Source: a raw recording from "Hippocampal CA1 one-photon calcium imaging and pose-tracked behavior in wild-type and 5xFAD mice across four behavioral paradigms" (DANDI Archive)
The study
A collection of 201 sessions from 47 wild-type and 5xFAD mice in open-field and contextual fear tasks, meant for asking how CA1 cells represent place, movement, objects and context across days, genotypes and treatments.

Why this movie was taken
It is one recording of many, not chosen for what it shows. Wild-type male H03, 6 months old, freely explores a 44 x 44 cm arena with four fixed objects, day 1 of 4. GCaMP6s brightens as calcium rises in active neurons of dorsal CA1, seen through a GRIN lens. Left: fluorescence. Right: local dF/F above each pixel's 30th percentile, diffuse background removed, black 0 to white +12.1%; field-wide changes show only on the left. The clip lasts 59.52 s, from 266 s into the session; each frame averages 7 (about 0.35 s), so faster changes are blurred. Pixels 2.12 µm; authors' motion correction; lossy compression leaves blocky texture. The mouse is not shown. Scored: object 3 at 21.2-22.4, 54.0-55.2 and 56.4-59.5 s; object 4 at 23.6-25.0 and 28.4-29.9 s; object 2 at 52.4-53.3 s; rearing 8.2-9.1 s; fastest 2 s mean 14 cm/s, at 48-50 s.

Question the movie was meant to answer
Which CA1 cells change in calcium signal, when, and is there any relation to the mouse's place, speed or object visits?

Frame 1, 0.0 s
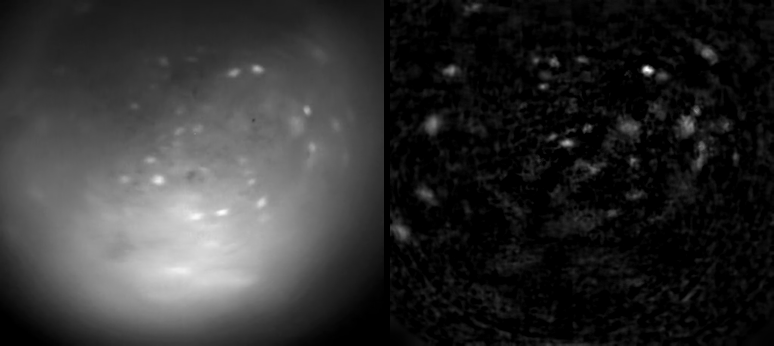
Dorsal CA1 is filmed here in an awake, exploring mouse. Its pyramidal neurons receive input from CA3 and entorhinal cortex. In other work, many fire in bursts when the animal crosses a particular place, and some are also modulated by speed or objects. Spikes open voltage-gated calcium channels, and GCaMP6s binds the calcium that enters. The indicator decays over about a second or more, so each bright cell reports recent firing rather than single spikes. With four fixed objects on day 1, the recording asks which cells become active, and whether they do so with place, movement or object visits.

At this moment activity is sparse, as expected of CA1. One neuron stands far above its own baseline, with a weaker neighbour beside it. A second, smaller group is active nearer the centre, and a few other cells are modestly raised. Several somata that are bright in raw fluorescence, including one of the brightest, barely appear in dF/F, so their brightness probably reflects high resting signal or indicator expression rather than a current burst. The broader, softer patches are probably out-of-focus cells or neuropil. No object visit or rearing is scored now, so this activity cannot yet be tied to behaviour.

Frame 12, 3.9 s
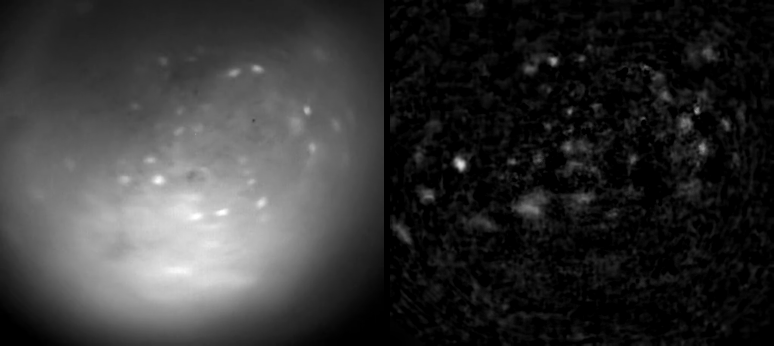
The active set of CA1 cells has turned over within four seconds. A neuron at baseline at 0.0 s fired strongly, reaching the top of the dF/F scale by 0.7 s. A close neighbour joined by 1.1 s but had fallen to about a third of the scale by 3.2 s, while the first cell is still declining now. That fast rise and slow fall fits a burst of spikes followed by calcium clearance and slow GCaMP6s unbinding; the longer plateau suggests more spikes in the first cell, though clipping hides its true peak. Their staggered onsets argue against the second signal being only scattered light from the first. The soft band beside them is probably out-of-focus cells or processes.

A broader cell nearby peaked around 1.1 s and another soma around 1.4 s, both then fading, and the neuron that led at the start fell to about half its level by 2 s. Such turnover would fit place cells firing in succession, but with no position shown and no behaviour scored, that is a guess. A diffuse patch now rising is probably out-of-focus activity.

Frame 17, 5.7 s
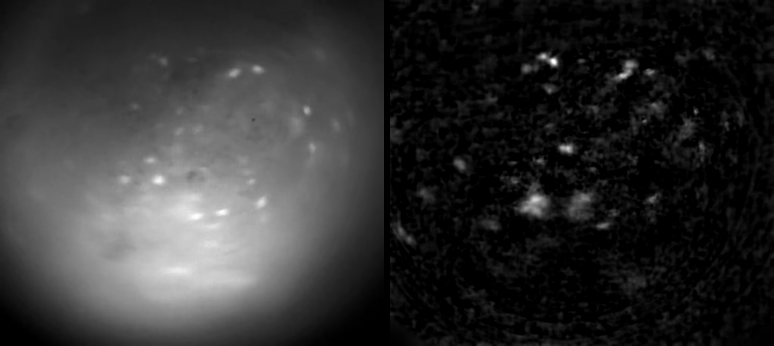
Activity in CA1 has passed to another small group of neurons while the cell that dominated the last interval recovers, its dF/F now a weak remnant. One central neuron climbed from near baseline at 3.5 s, was brightest around 5.0-5.3 s and is starting to fall. A rise spread over more than a second suggests continued spiking rather than one brief burst.

In a cluster farther up the field, one soma brightened further and a close neighbour joined by 4.3 s. Both have stayed high since, so repeated firing probably keeps calcium entering faster than it is cleared. Two cells toward the opposite edge dimmed, so this is not a shared rise.

The diffuse patch noted earlier has strengthened and gained a brighter core, with a second patch beside it, probably from deeper active cells or neuropil. At 5.7 s new signal covers one member of a pair of bright somata and a spot between the two, while its partner stays flat. A sideways shift of under 1 µm is measurable here, but it would dim the spot between them rather than brighten it, so firing is likelier. Still no scored behaviour accompanies this turnover.

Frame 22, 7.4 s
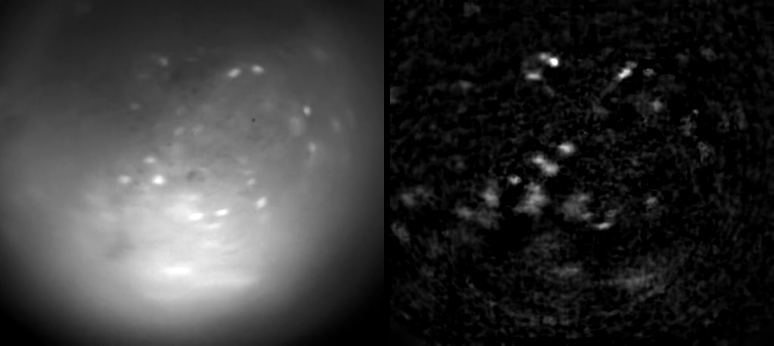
CA1 is recruiting neighbours around cells that were already active, rather than replacing the whole set. Beside the central neuron, two adjacent cells emerge from near baseline at about 6.0 s, are distinct by 6.4 s and are still strengthening, while a smaller soma nearby rises more slowly. The central neuron itself has held its level instead of falling further, so more spiking has probably kept its calcium up. In the upper cluster, the leading soma stays near the top of the scale and another neighbour joins at 6.4 s.

These staggered rises could reflect shared input or overlapping place fields, but neighbouring CA1 cells often code unrelated places in other work (PMC12933062), so that is a guess.

At the bright pair, two neighbouring signals part company. One bright soma has stayed high, at about 8-9% dF/F, since 6.0 s, probably through continued spiking. The spot beside it peaks at the same moment and then loses over half its signal, as a shorter burst would. The other bright soma stays near baseline. The faint tail could be a process, or motion along a tissue brightness edge. The two diffuse patches soften as others appear to one side, probably out-of-focus activity. All this precedes the rearing at 8.2 s.

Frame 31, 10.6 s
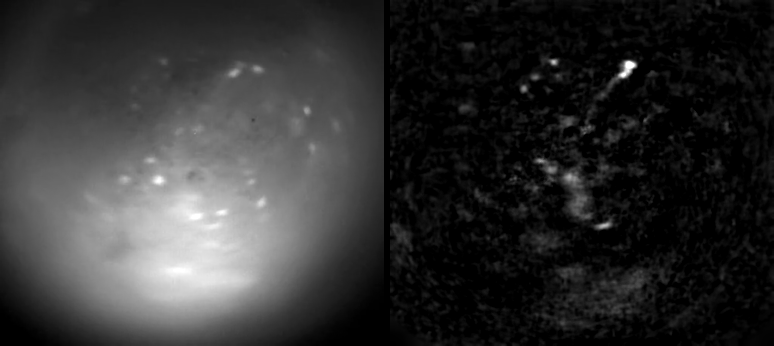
CA1 activity thins out around the rearing bout and then restarts in a different set of cells. The central neuron, the leading soma of the upper cluster and the soft patches all weaken between 7.8 and 9.2 s, which fits calcium clearance after firing stopped. One of the two cells recruited beside the central neuron instead strengthens at 8.1 s, stays bright until about 9.9 s, then drops by 10.6 s. It was already active before the animal reared, so a single bout cannot make it a rearing cell.

At 9.6-9.9 s the upper cluster fires again. Its leading soma rebounds and one dimmer member brightens and fades within about a second, suggesting brief bursts, while another stays modestly raised. At the bright pair, one soma has dimmed but not recovered fully by 9.6 s, then climbs again toward the top of the scale. The spot between the pair jumps from near baseline to saturation by 10.3 s and also shows as a distinct spot in raw fluorescence, so a neighbouring cell is firing there. The other bright soma stays silent, which argues against motion of the whole pair. The accompanying streak may be a process, but motion along the tissue edge remains possible. A soft band newly raised near the centre is probably out-of-focus activity.

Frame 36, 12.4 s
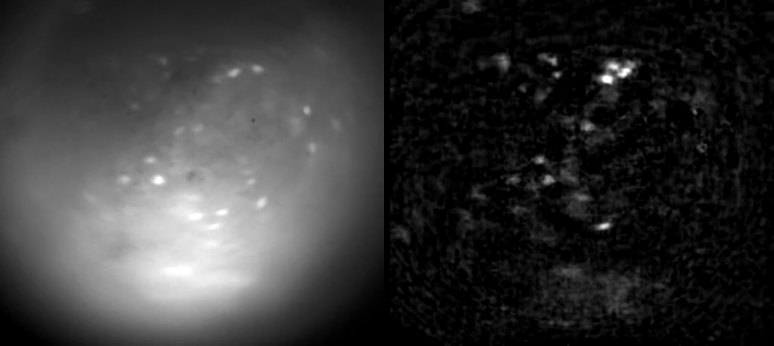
CA1 activity is passing to immediate neighbours at the bright pair. The cell between the two somata holds near the top of the scale until 11.3 s, then dims. Separate spots break out around it from 11.7 s, and another beside the pair brightens steeply to the top of the scale by 12.4 s. One of the bright somata itself stays high throughout, probably through continued spiking, while the other remains silent. Small shifts at bright somata could produce some of this pattern, but the late, compact rises are probably new firing. The streak fades over the same second, so it does not simply follow the total signal of the group. A spot near its far end strengthens instead and coincides with a soma visible in raw fluorescence, so it is probably a separate neuron.

The soft central band decays from 11.0 s, while the elongated cell next to it brightens further to 12.0 s, so new spiking probably drives that cell alone. In the upper cluster, two neighbours peak near 11.3-11.7 s and then weaken. The brightest raw soma, which had been creeping up from baseline, steps up modestly at 11.3 s, so it may be firing weakly. No behaviour is scored here.

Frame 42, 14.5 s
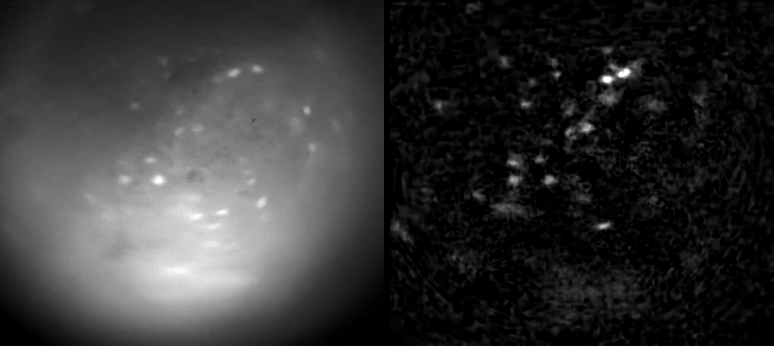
CA1 recruits cells away from the bright pair while activity there narrows to fewer neurons. A previously quiet neuron far to one side jumps within one averaged frame at 13.1 s, peaks at 13.5 s and has fallen to about half by 14.5 s, as a single short burst followed by calcium clearance would produce. Beside the brightest raw soma, which keeps its modest signal, two neighbours emerge at 13.8 s. One rises quickly and the other strengthens through 14.5 s. Fine ripples also appear along tissue edges then, so a small shift may contribute, but the second cell's continued rise favours firing.

In the bright group, one spot fades after 13.5 s while two compact signals stay near the top of the scale, one of them on a member of the bright pair, probably through continued spiking. A softer neighbour brightens between 13.1 and 13.8 s, and the soma-sized spot beyond it persists and gains a companion, supporting a separate neuron there. The long-lasting elongated cell slowly dims. No behaviour is scored.

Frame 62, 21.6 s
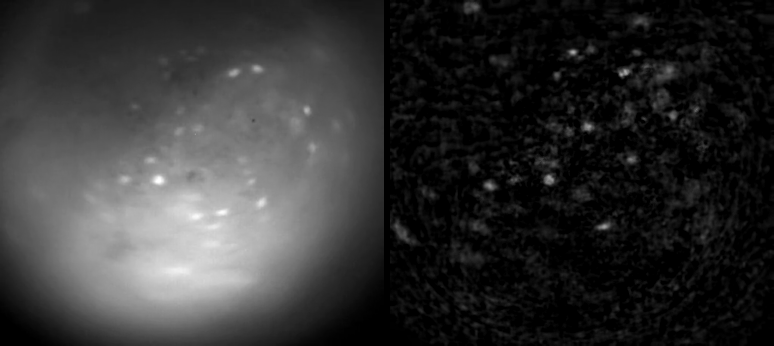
CA1 activity moves through several brief bursts, then weakens as the mouse reaches object 3. At the bright pair, the neighbour beside it falls sharply by 15.6 s, while the active member of the pair itself stays near the top of the scale until about 20.2 s, probably through repeated spiking, before calcium clearance takes over. Two other neurons ignite at 14.9-15.2 s. One fades by about 17.0 s and the other, which peaks at 15.9-16.7 s, by 18.1 s, so they probably fired bursts of different length.

The neighbour that had fallen then recovers and peaks again at 18.8 s. A nearby soma flares at 17.4-17.7 s, and the brightest raw soma climbs to about 10% dF/F at 19.1 s, which makes real firing there likely. At 19.8 s a further set of neighbours between these groups brightens briefly. Shared input could explain this near-coincidence; a small focus shift could contribute, but the staggered onsets argue against it as the sole cause.

At 21.6 s, early in the visit, a few somata are modestly raised. One visit cannot establish an object response, and the main decline was already under way at 20.5 s.

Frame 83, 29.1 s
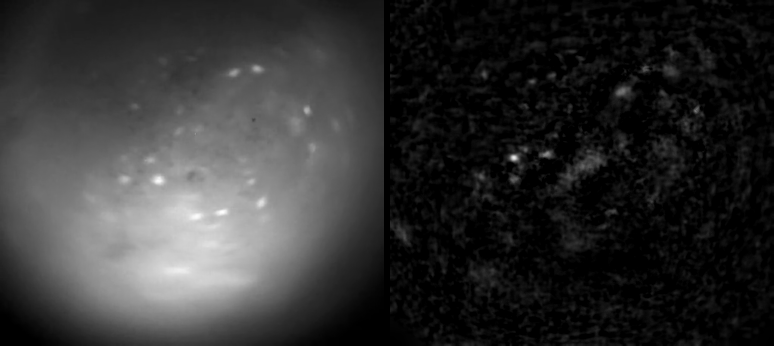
Two CA1 cells switch on during the object 3 visit, and different cells replace them between two visits to object 4. A broad cell has been rising since 20.9 s and peaks at 22.3 s. A distant compact soma leaves baseline at 22.0 s, less than a second after the mouse reaches object 3, and also peaks at 22.3 s. The first dims and the second is gone by 24.1 s, while the brightest raw soma returns to baseline. The compact soma's timing fits an object response, but a single visit cannot separate object from place.

A central neuron is already strong at 23.4 s, just before the first object 4 visit, dips slightly and peaks again at 25.2 s as the visit ends, then falls by 26.6 s, so it probably fired two bursts. A bright soma near the edge, raised since before the visit, stays active until about 28.0 s, suggesting further spiking.

At 29.1 s, during the second visit, both are weak or near baseline and a different compact soma jumps up to lead. This argues against a simple object 4 response in either cell, though approach direction or position could differ. The soft round signal at 26.6 s and the broad central patches at 27.6-29.1 s are probably out-of-focus cells or neuropil.

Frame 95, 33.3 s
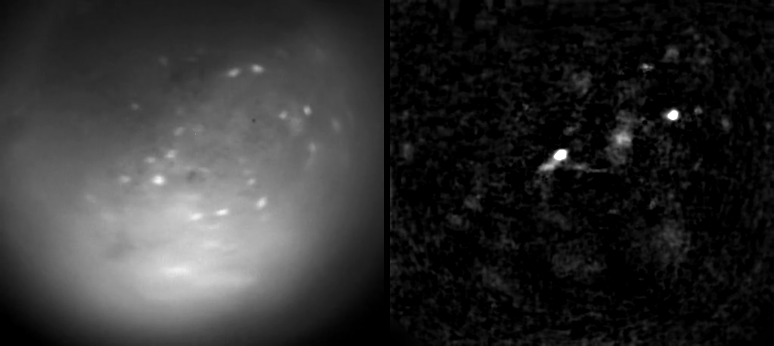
CA1 switches to a new active set about two seconds after the second object 4 visit. The compact soma that led at 29.1 s saturates from 29.4 to 30.5 s, then falls to about half by 31.5 s and a trace by 32.6 s, as expected when firing stops and calcium clears. Its peak overlaps the visit's end, but it did not stand out during the first visit, so an object 4 response remains unproven.

Two separated neurons then jump from baseline between 31.2 and 31.9 s. One stays at the top of the scale to 33.3 s, probably through further spiking or a large initial burst. The other, central, is already dimming by 32.6 s as an immediate neighbour emerges, and that neighbour dominates by 33.3 s. Both long-lasting cells also become distinct somata in raw fluorescence, supporting real firing. The thin streak beside the central pair could be a process or slight motion along a vessel edge. A strengthening soft patch is probably out-of-focus activity. No behaviour is scored during this handover.

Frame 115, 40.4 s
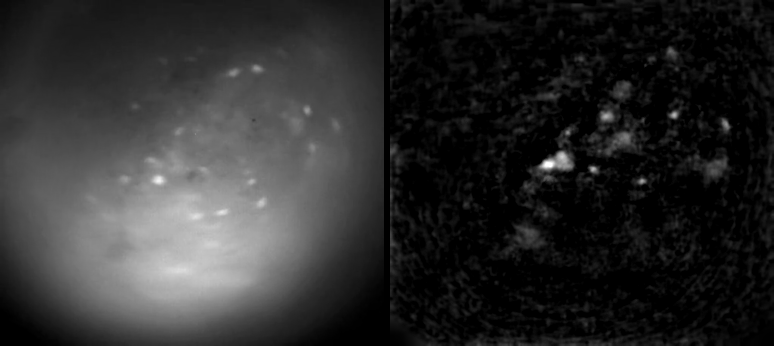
CA1 now keeps one local group active through staggered firing, while the other long-lasting neuron winds down to a sustained lower level. In the central group, the cell that led at 33.3 s stays bright at 34.4 s. By 35.8 s the spot on its flank has become at least as strong, and a third, dimmer neighbour is raised. All three weaken by 37.9 s, but the flanking spot and a broader neighbour are strong again at 40.4 s. That rebound needs new calcium entry, so the flanking cell probably fired at least two bursts.

The distant neuron stays saturated until about 37.2 s, falls to little over half the scale by 39.0 s, and then levels off at 5-7% dF/F to 40.4 s. Calcium clearance explains the fall; the plateau suggests weaker further spiking. Brief bursts elsewhere at about 34 s largely fade within two to three seconds, while two compact cells and a third soma emerge between 37.2 and 40.4 s.

The thin streak is gone by 34.4 s while the adjacent soma stays bright, which favours slight motion over that cell's process. The soft central patch peaks near 37.9 s, probably out-of-focus activity. No behaviour is scored.

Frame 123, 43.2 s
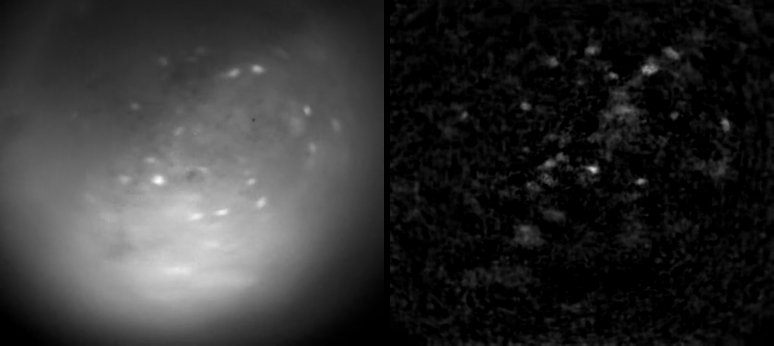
The central CA1 group stops firing and decays while scattered cells brighten. The flanking neuron and its broader neighbour stay strong to 41.8 s, and a narrow pair of spots beside them is weakly raised by 41.5 s, probably through further firing. All are weaker at 42.2 s and then fall to faint remnants by 42.9-43.2 s. The two main cells halve in about 1.1 s, the same pace at which other bursts in this recording decay, so calcium clearance after firing stopped is enough to explain the loss.

From 42.5 s one of the bright pair rises, and several widely spaced somata follow over the next second or so. Fine structure in the raw image keeps the same sharpness across this step, so a change of focus is not needed to explain the switch. Near-coincident bursts from shared input are a guess.

A compact soma beside the old group strengthens at 41.5 s and stays bright, while another holds steady, so the loss is not field-wide. Another soma, near the soft patch, fades gradually from 40.7 s, as calcium clearance would produce. No behaviour is scored.

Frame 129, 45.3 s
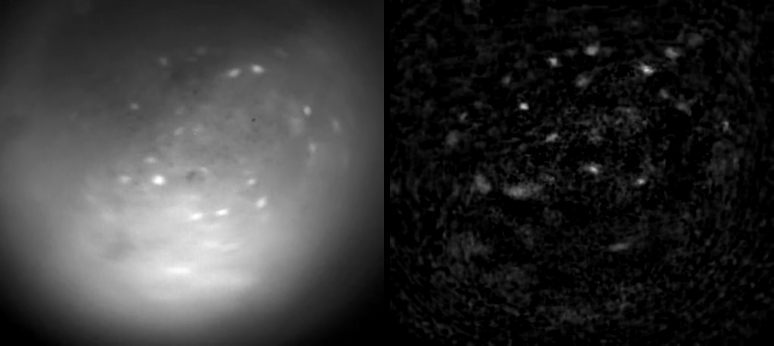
CA1 activity stays sparse, and its cells follow separate time courses, as independent firing would produce. One neuron between the old central group and the upper cells climbs from a trace at 43.2 s to a clear peak at 44.3 s, then eases to about two-thirds by 45.3 s, as a short burst followed by calcium clearance would produce. A compact soma to one side strengthens over the same second but stays raised, and two upper somata do the same, probably through further spiking. The soma beside the old group holds its signal with only slight dimming, and one of the bright pair also persists.

The soft central patch decays steadily after 43.6 s. A broad, elongated signal instead builds beside the brightest raw soma from 44.3 s, with a softer companion. Neither is distinct in raw fluorescence, so these are probably out-of-focus cells or neuropil.

Diffuse raw fluorescence has risen by about a fifth across the field since 40.4 s, while mean speed went from 1 to 8 cm/s. Neuropil calcium rising with movement could explain this, but tissue movement, blood flow or illumination could too. No object visit is scored.

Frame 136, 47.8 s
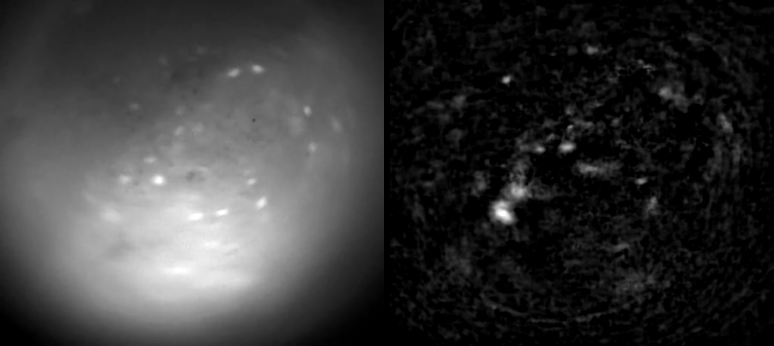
CA1 shifts to a new group of cells near the brightest raw soma. A broad cell there jumps from near baseline between 46.4 and 46.8 s and keeps strengthening to 47.8 s, when a soft patch also shows in raw fluorescence. The continued climb suggests sustained spiking, probably in a cell slightly out of focus. An adjoining lobe rises with it where the elongated signal had been fading, so a second cell or scattered light could contribute. A compact soma nearer the centre appears at 47.1 s and persists. It lies where the central neuron fired at 4-8 s, so this is probably the same cell active again. A distant soma jumps over the same second.

Several upper somata fade to baseline by 46.8 s, as calcium clearance would produce, and the soma beside the old group weakens as a faint broad streak appears next to it, probably an out-of-focus source. A measured sideways shift of under half a micrometre is too small to create the broad cell's signal. A link to movement is possible but unproven from one episode.

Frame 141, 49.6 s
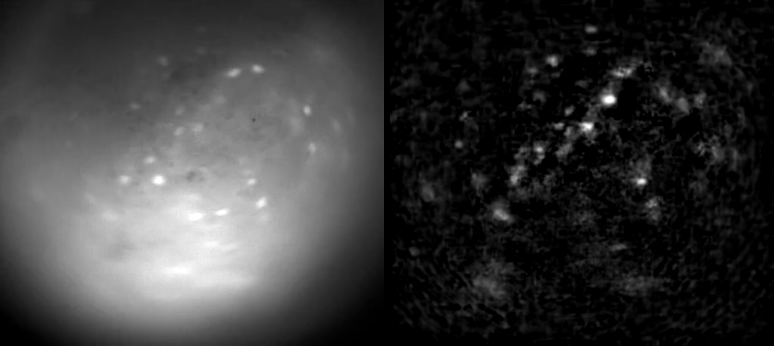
CA1 activity shifts along a diagonal row of cells during the fastest running, and diffuse fluorescence rises with it. The broad cell near the brightest raw soma fades steadily from 48.2 s, as expected if its burst ended and calcium is clearing. Several cells farther along the row brighten at 48.5 s. One of them keeps climbing to 49.2 s, and a compact neighbour beyond it jumps from near baseline at 48.9 s almost to the top of the scale at 49.2 s and stays there. Their compact shapes and separate onsets favour new firing. A soma well away from that edge also strengthens through 49.6 s, and an upper soma returns, probably by spiking.

The fainter signal linking the row follows the tissue brightness edge. The measured sideways shift here, about half a micrometre, can produce such edge signals up to about 3% dF/F but not the bright cells, so the faint link is not good evidence of a travelling wave.

Raw fluorescence across the field has climbed about 9% since 47.1 s. Neuropil calcium rising with running could explain this, but tissue movement, blood flow or illumination could too. Speed could also drive the row cells, but one run cannot separate it from place.

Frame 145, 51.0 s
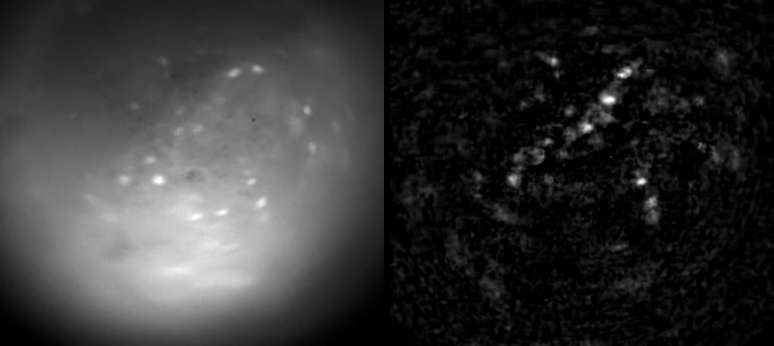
CA1 keeps the diagonal row active just after the fastest running, while diffuse fluorescence falls across the field. The compact neuron that saturated at 49.6 s stays near the top of the scale to 50.7 s and is only slightly weaker at 51.0 s, so further spiking or slow GCaMP6s decay could sustain it. At the row's far end, one of the bright pair strengthens by 50.3 s and remains raised, probably through new firing, and an upper soma peaks at 50.0 s. Other row signals trace soma edges, including a partial ring around one cell near the brightest raw soma, so a small shift still contributes.

Away from the row, the compact soma persists as a neighbouring signal lengthens into two spots, perhaps a second cell. The broad cell declines further.

Raw background drops by about 10% between 50.0 and 51.0 s, in nearly the same proportion in bright and dark tissue, as mean speed falls from 14 to 9 cm/s. Reduced neuropil calcium after running could explain this, but so even a change could also come from movement, blood flow or illumination. No object visit is scored yet.

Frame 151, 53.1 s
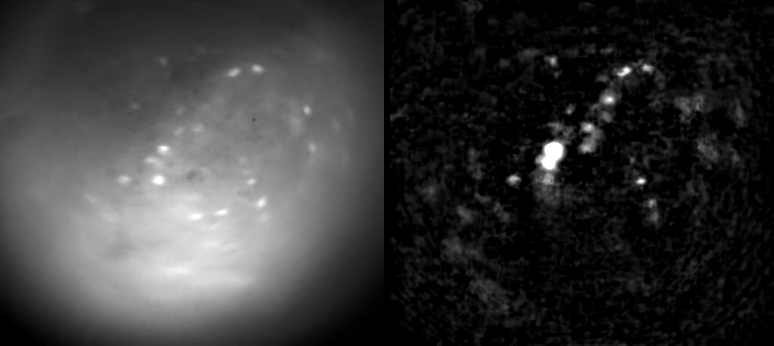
A CA1 neuron near the brightest raw soma fires the strongest burst of this interval during the object 2 visit. It is near baseline at 52.4 s, a compact bright spot at 52.8 s and beyond the top of the scale by 53.1 s, when it is also a clear new soma in raw fluorescence. A second lobe saturates beside it. It lies where the flanking neuron of the central group fired at 32-42 s and has its own peak in raw fluorescence, so that neighbour is probably firing too, with some spread light added. The soft halo next to them, which includes a small rise at the brightest raw soma, is probably scattered light or neuropil. The steep rise suggests a dense spike train. It begins as the mouse reaches object 2, but with only one such visit in the clip, place or approach path could explain it equally well.

Along the diagonal row, a cell between the two leaders brightens at 51.7 s, then weakens, and the compact neuron dims gradually, as calcium clearance would produce. The other member of the bright pair emerges by 52.8 s. The partial ring is gone by then, consistent with the small shift suspected earlier.

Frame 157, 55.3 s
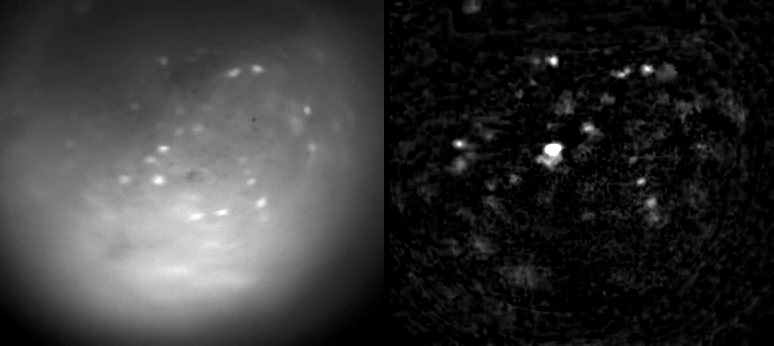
The CA1 neuron that burst during the object 2 visit is now recovering, while a cell seen at the first object 3 visit fires again as the mouse returns to object 3. The bursting cell's signal stays saturated over its full area for about a second, and then its bright area shrinks steadily to a still-saturated core by 55.3 s. That fits firing slowing or stopping after a dense burst, with calcium clearance and slow GCaMP6s decay carrying the signal beyond the object 2 visit. The adjoining lobe has dimmed faster, to well below its peak, as a neighbour's smaller burst would. The halo has largely gone by 54.2 s.

A distant compact neuron leaves baseline at 54.6 s, about 0.6 s after the mouse reaches object 3, and is brightest at 54.9 s. It is the same soma that flared at 22.0-22.7 s during the first object 3 visit, after a similar delay, and it was near baseline or only weakly raised in between. That makes it the best candidate here for a response tied to object 3, its location or the approach to it; two events cannot tell these apart. An upper soma climbs close to the top of the scale by 55.3 s, but it was already active before the visit. Along the row, most cells dim while one of the bright pair holds, probably through further spiking.

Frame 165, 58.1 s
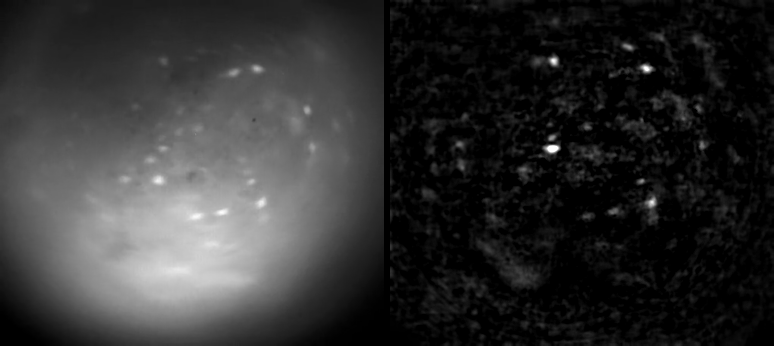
The CA1 neuron near the brightest raw soma keeps recovering from its object 2 burst, its saturated area shrinking through 58.1 s, while two cells from the clip's opening seconds fire together again between the object 3 visits. The neuron that dominated at 0.7-3 s jumps at 55.3-55.6 s, and the broader cell that accompanied it then rises with it, clear by 56.0 s. Both fade afterwards, as calcium clearance would produce. Their pairing twice in a minute suggests shared input or a shared place, but that is a guess.

The compact object 3 cell had fallen to under half its peak by 56.3 s and shows no clear new rise after the mouse returns at 56.4 s. It was still recovering and only 1.2 s had passed, so this weakens a simple object 3 response without excluding one.

A compact spot beside the recovering neuron jumps at 56.0 s and has dropped to about half by 58.1 s, as a neighbour's burst would. One of the bright pair persists, and a lower soma strengthens from about 54.6 s to 57.4 s, so its rise began before the last visit. Raw background falls about 11% from 55.6 to 58.1 s as mean speed drops from 9 to 4 cm/s, which could reflect less neuropil calcium, movement or illumination.

